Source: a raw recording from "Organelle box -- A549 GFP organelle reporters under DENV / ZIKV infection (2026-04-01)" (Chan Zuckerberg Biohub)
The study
Live A549 human lung adenocarcinoma cells, each well carrying one GFP-tagged organelle marker (SEC61B, TOMM20, EEA1 or CLTA), were imaged in 3D every 6 h on a spinning-disk confocal. Wells were uninfected, or infected with dengue or Zika virus, two replicate wells each per marker.

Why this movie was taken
It is one field of many in a systematic collection, not chosen for what it shows. This is dengue well A3. Left: GFP-SEC61B, marking endoplasmic reticulum, as a maximum projection that may not span the full cell depth; gamma 0.7, fixed contrast, brightest parts can saturate. Right: label-free phase, one plane, reconstructed from brightfield. Scale 0.352 µm per pixel, so each panel is about 210 µm wide. Only 4 frames, at 0, 6, 12 and 18 h after the first; filming began a few hours after virus was added, exact delay and dose not given. No channel shows which cells are infected, and cells can move, divide or detach unseen between frames. Bleaching, drift and focus are uncorrected. Matching uninfected and Zika fields exist for comparison.

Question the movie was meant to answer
In a dengue-exposed well, do the distribution and brightness of the ER marker, and the shape and number of the cells, change over 18 h, and if so, how?

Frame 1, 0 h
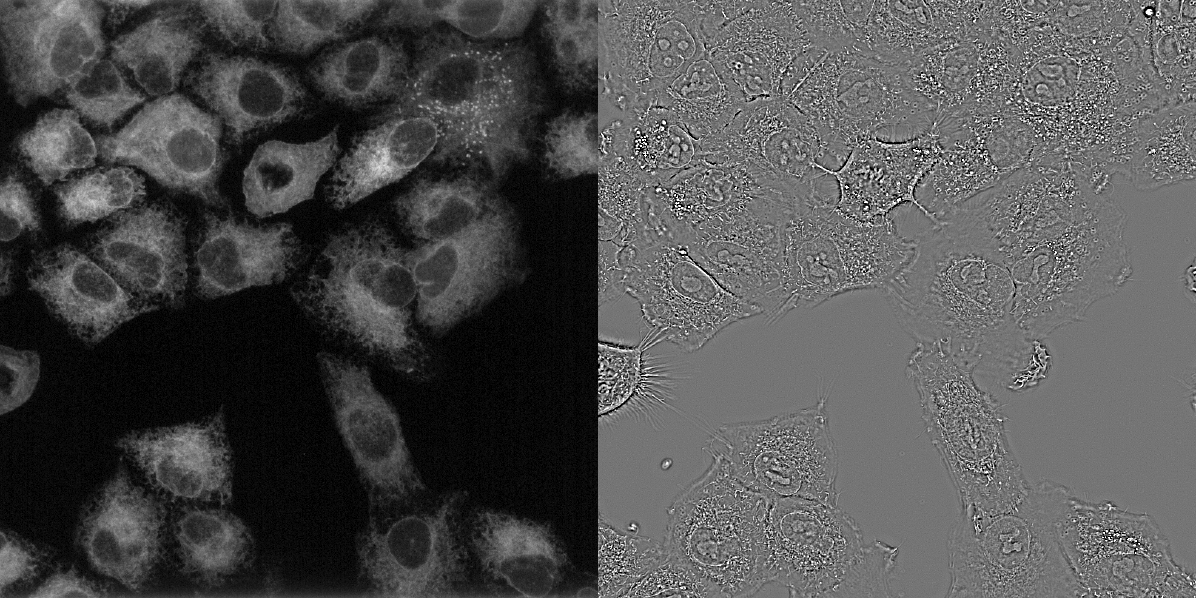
These A549 cells carry GFP on SEC61B, the tail-anchored β subunit of the Sec61 translocon, so the marker traces the ER membrane where secretory and membrane proteins enter. Dengue depends on this compartment: in other work, its RNA is translated into a polyprotein threaded through the ER membrane, and viral proteins then bend that membrane into replication vesicles. The experiment asks whether such remodelling, or cell stress and loss, becomes visible over 18 h.

A few hours after exposure, most cells still have ordinary ER architecture. SEC61B outlines nuclei, is densest beside them, where sheets and stacked tubules probably concentrate, and loosens into a lacy network toward the thin cell margins. One envelope folds deeply into its nucleus, a common feature of cultured cancer cells. Most cells are spread, with clear nucleoli, in a loose epithelial sheet bordering open substrate.

A few cells differ. One large, dim cell contains scattered SEC61B puncta, possibly ER whorls, aggregates or lysosomal material. A compact cell with concave edges is probably in mitosis: it has lost its nuclear envelope, evenly distributed ER surrounds an irregular ER-free centre, and phase shows chromosome-like bodies there. A cell at the field's edge has a similar ER-free centre and bristles with retraction fibres, the adhesive tethers left when cells round to divide, so it is probably dividing too. None of this identifies infection, so these cells form the baseline.

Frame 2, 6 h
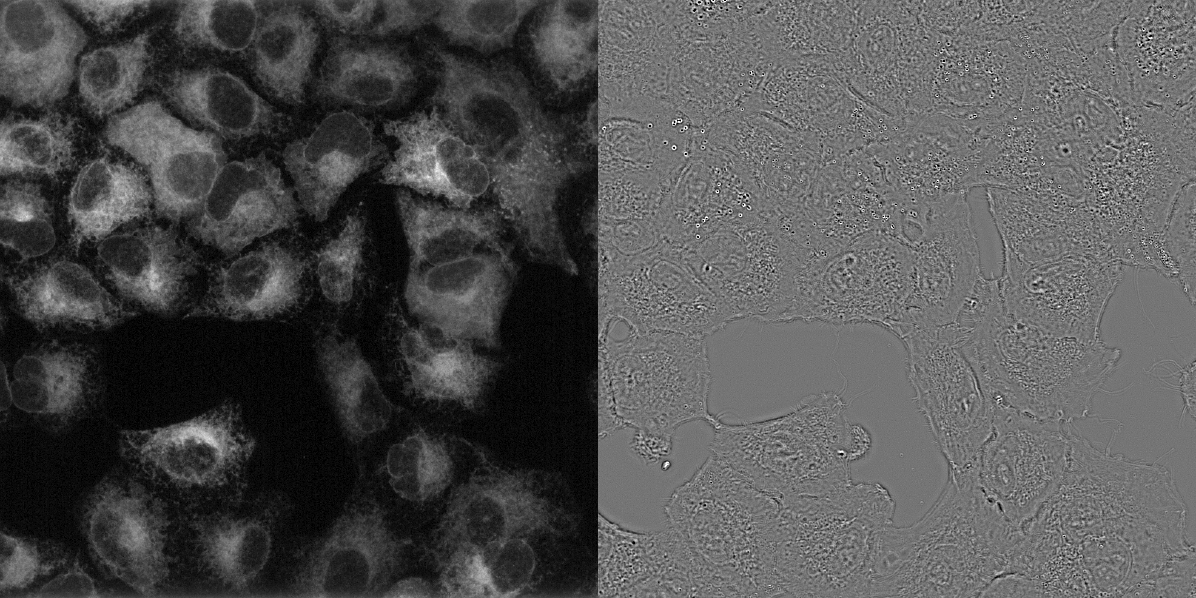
The cells are spreading, dividing and reconnecting, with no sign of widespread dengue-induced damage. Thin lamellae have advanced over open substrate, joining the upper sheet to the lower cells and narrowing the gap. Division has probably completed in the compact, concave-edged cell: two flat cells with intact nuclei and matching ER caps lie near its former place and may be its daughters. The edge cell's place also holds a flat interphase cell, as expected if it too finished mitosis and respread, although replacement between frames cannot be excluded. A few more nuclei are in view, from division or migration.

SEC61B now forms a more distinct dense mass beside the nucleus in several cells, sometimes nestled in a nuclear indentation, while lacy ER still reaches the margins. In other work, flavivirus-infected cells gather ER into perinuclear replication compartments (PMC10754076), but crowding and polarised migration can also concentrate ER there. Uninfected fields at this time show the same broad perinuclear bias and few compact spots, so the early difference is small. Nuclear lobing changes too, but uninfected nuclei are equally lobed, so it is not an infection mark. The large punctate cell persists with fainter, sparser puncta, perhaps through turnover, dispersal or a focus shift.

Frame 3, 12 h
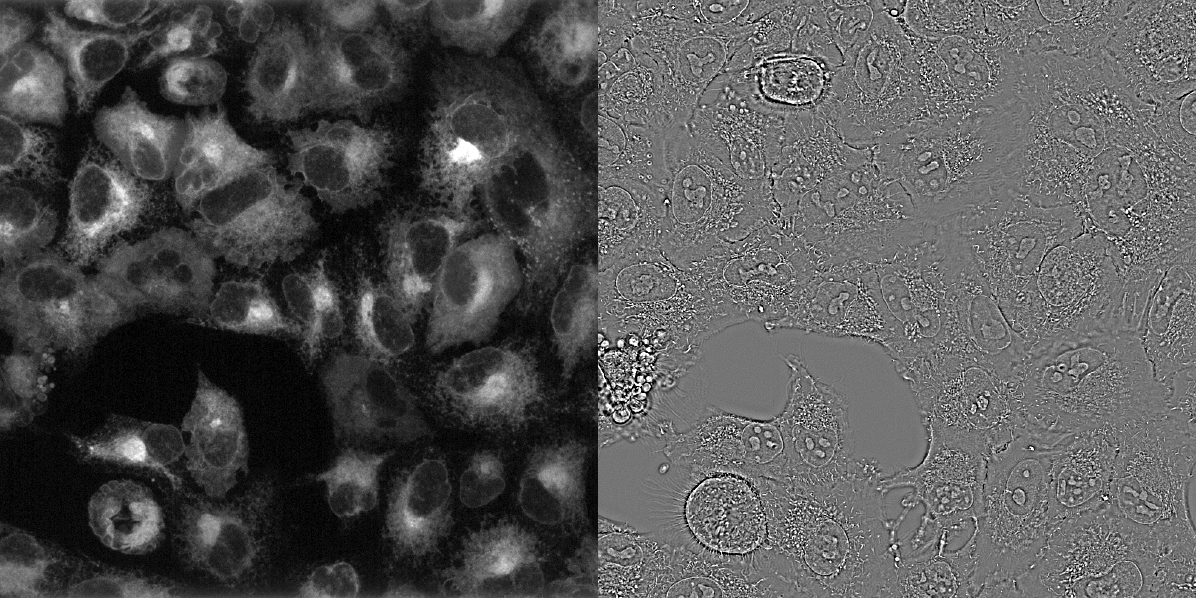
The ER is now reorganising in many cells: SEC61B has condensed from a diffuse perinuclear haze into compact patches or crescents pressed against the nucleus, while lacy tubules persist around them. The brightest, about 46 µm² and saturated, has formed in a cell whose ER was merely dense beside the nucleus at 6 h. This goes beyond the mild bias at 6 h, and it spans both crowded cells and cells beside open substrate. Two uninfected fields at the same time almost lack such patches, even where cells are crowded, whereas fields from both dengue wells have dozens; this weakens packing and tagging alone as causes. Dengue-induced membrane growth around replication sites is therefore the leading explanation, and in other work perinuclear ER signal rises in dengue-infected but not uninfected cells over 20 h (PMC9640912). ER stress following infection could contribute.

The sheet keeps growing, closing the right-hand gap. Two cells have rounded up; both hold chromosome-like bodies in an irregular, ER-poor centre and are probably in mitosis, and both keep a lopsided SEC61B mass, so ER clustering has not blocked entry into division. At the left edge, a cell has collapsed into blebs, probably dying, but isolated blebbing bodies also occur without virus. In the large cell, the puncta remain dimmer than at baseline, and a few are now clustered by the nucleus.

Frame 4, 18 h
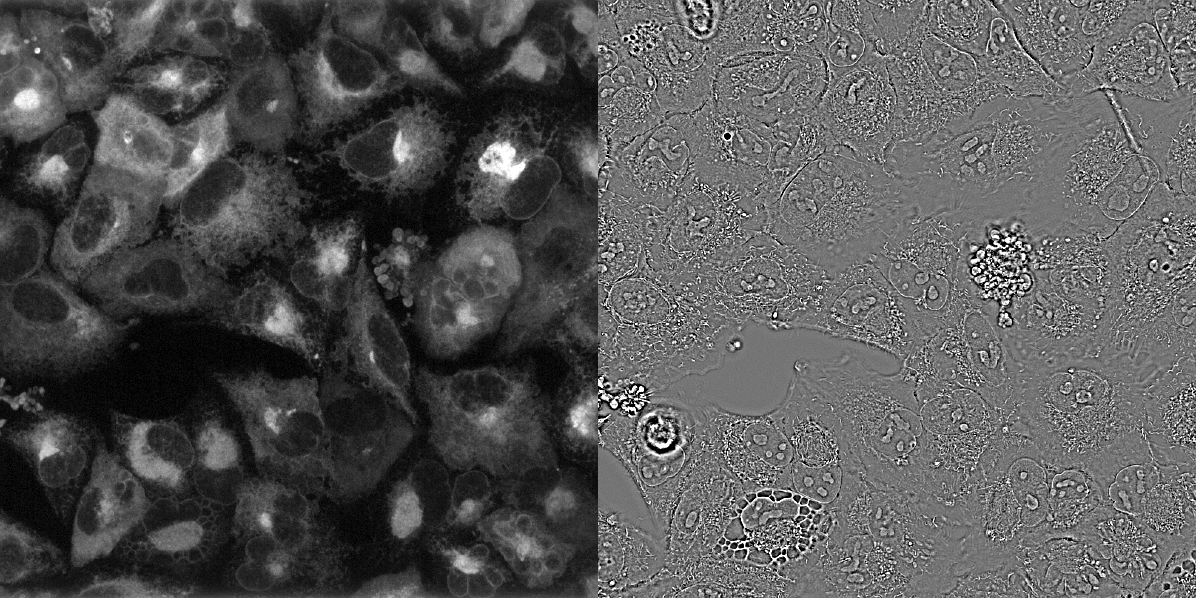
Dengue-well ER remodelling has advanced, and a few cells now show injury. SEC61B masses beside nuclei are brighter or more sharply bounded in many cells: the saturated patch has enlarged from about 46 to 65 µm² and contains dark holes, while another cell's diffuse haze has become a hard-edged crescent. Lacy ER persists around both, so this is local accumulation rather than network collapse. Several lower cells carry smooth, dense ovals; phase shows a separate nucleus beside the clearest of them, so these too are cytoplasmic ER masses. Uninfected fields remain almost free of compact masses at this time, so the remodelling goes with dengue exposure; piled-up viral replication membranes fit best, with ER stress a possible contributor.

A lower cell has filled with large vacuoles whose walls carry SEC61B, surrounding an intact-looking nucleus and one such oval. Zika can produce ER-derived vacuoles in other work (PMC6971992), but ER squeezed between swollen endosomes would look similar. The smooth cell that held a crescent now has several rounded ER-bounded compartments, either a multilobed or fragmented nucleus, perhaps after faulty division, or vacuoles; an uninfected cell also forms a multi-chambered nucleus.

A blebbing body containing SEC61B lies among the central cells, probably a resident that died. Loss remains scattered and comparable bodies occur in an uninfected field, while neighbours keep narrowing the gap. Infection of any single cell remains unproven.

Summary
SEC61B belongs to the translocon that admits new proteins into the ER. In other work, dengue uses this entry site for its polyprotein and then bends ER membrane into replication compartments.

At 0 h, most cells had dark nuclei ringed by ER that loosened into lace at the margins; one carried puncta and two were probably in mitosis. By 6 h, these had probably divided, lamellae were closing open substrate and some perinuclear ER was denser. By 12 h, many cells had compact SEC61B masses beside the nucleus, one saturated; two more cells were probably in mitosis, and another was blebbing. By 18 h, the masses were brighter and sharper, one apparently enlarged and containing holes. One cell was filled with vacuoles, and a second blebbing body lay among the central cells, either a dead resident or debris that settled there.

The sheet kept spreading, so secretory membranes reorganised while most cells stayed attached. Uninfected fields grew crowded almost without compact masses, so local virus-driven membrane growth fits best; flavivirus-infected cells concentrate ER in perinuclear replication compartments in other work (PMC10754076). ER stress may contribute. Cell identities across 6 h gaps are inferred.

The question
Yes for the ER. SEC61B shifts from mostly diffuse perinuclear haze (0 h) through mild concentration (6 h) to compact, brighter masses (12 and 18 h), while peripheral lace persists. By one contrast threshold, compact masses rise from 0 to 9, 28 and 31, covering about 700 µm² at 18 h. Two other dengue fields, one from each well, reach about 1,100 and 1,250 µm²; uninfected fields from two wells have at most about 20 µm², and one Zika field about 160 µm². The brightest parts gain signal while the typical cell area does not, so this is local concentration rather than general brightening; focus, projection depth and saturation limit exact values. Some cells stay dim and diffuse.

Cells become more crowded; a few round, bleb or vacuolate (12 and 18 h). By rough count, nuclei in view rise from about 30 to 45, so division or immigration exceeds visible loss. Rounding, nuclear lobing and isolated blebbing also occur without virus, so only the ER masses clearly separate the wells. Few fields were compared and no channel reports infection, so the link is to dengue exposure, not to infected cells.

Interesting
1. The saturated mass with dark holes (12–18 h) could be viral membrane, or stacked ER. Weak GFP dimerisation can stack ER, but uninfected cells carrying the same tag rarely form bright spots, so the tag alone is not enough; it could still exaggerate a viral effect. Even monomeric tags can accompany stacking (PMC2737311), so correlative electron microscopy with dsRNA and NS3 staining is the better test.

2. Several lower cells at 18 h contain smooth, bright SEC61B ovals, one near the centre of the vacuolated cell. Phase shows a separate nucleus with nucleoli beside this oval and another clear example, so these are dense cytoplasmic ER, not GFP inside nuclei. Whether they hold viral replication sites is unknown; dsRNA staining would tell. The surrounding vacuoles could be dilated ER or swollen endosomes; luminal ER and LAMP1 markers would help.

3. The smooth cell with a crescent at 12 h probably becomes the one with several rounded compartments at 18 h. This could be failed division, a multilobed nucleus or vacuolation; an uninfected cell shows a similar multi-chambered nucleus, so virus need not be the cause. Moderate confidence in the change, low in the cause. Imaging every 10 minutes with labelled histone and an infection reporter, alongside uninfected cells, would test it.

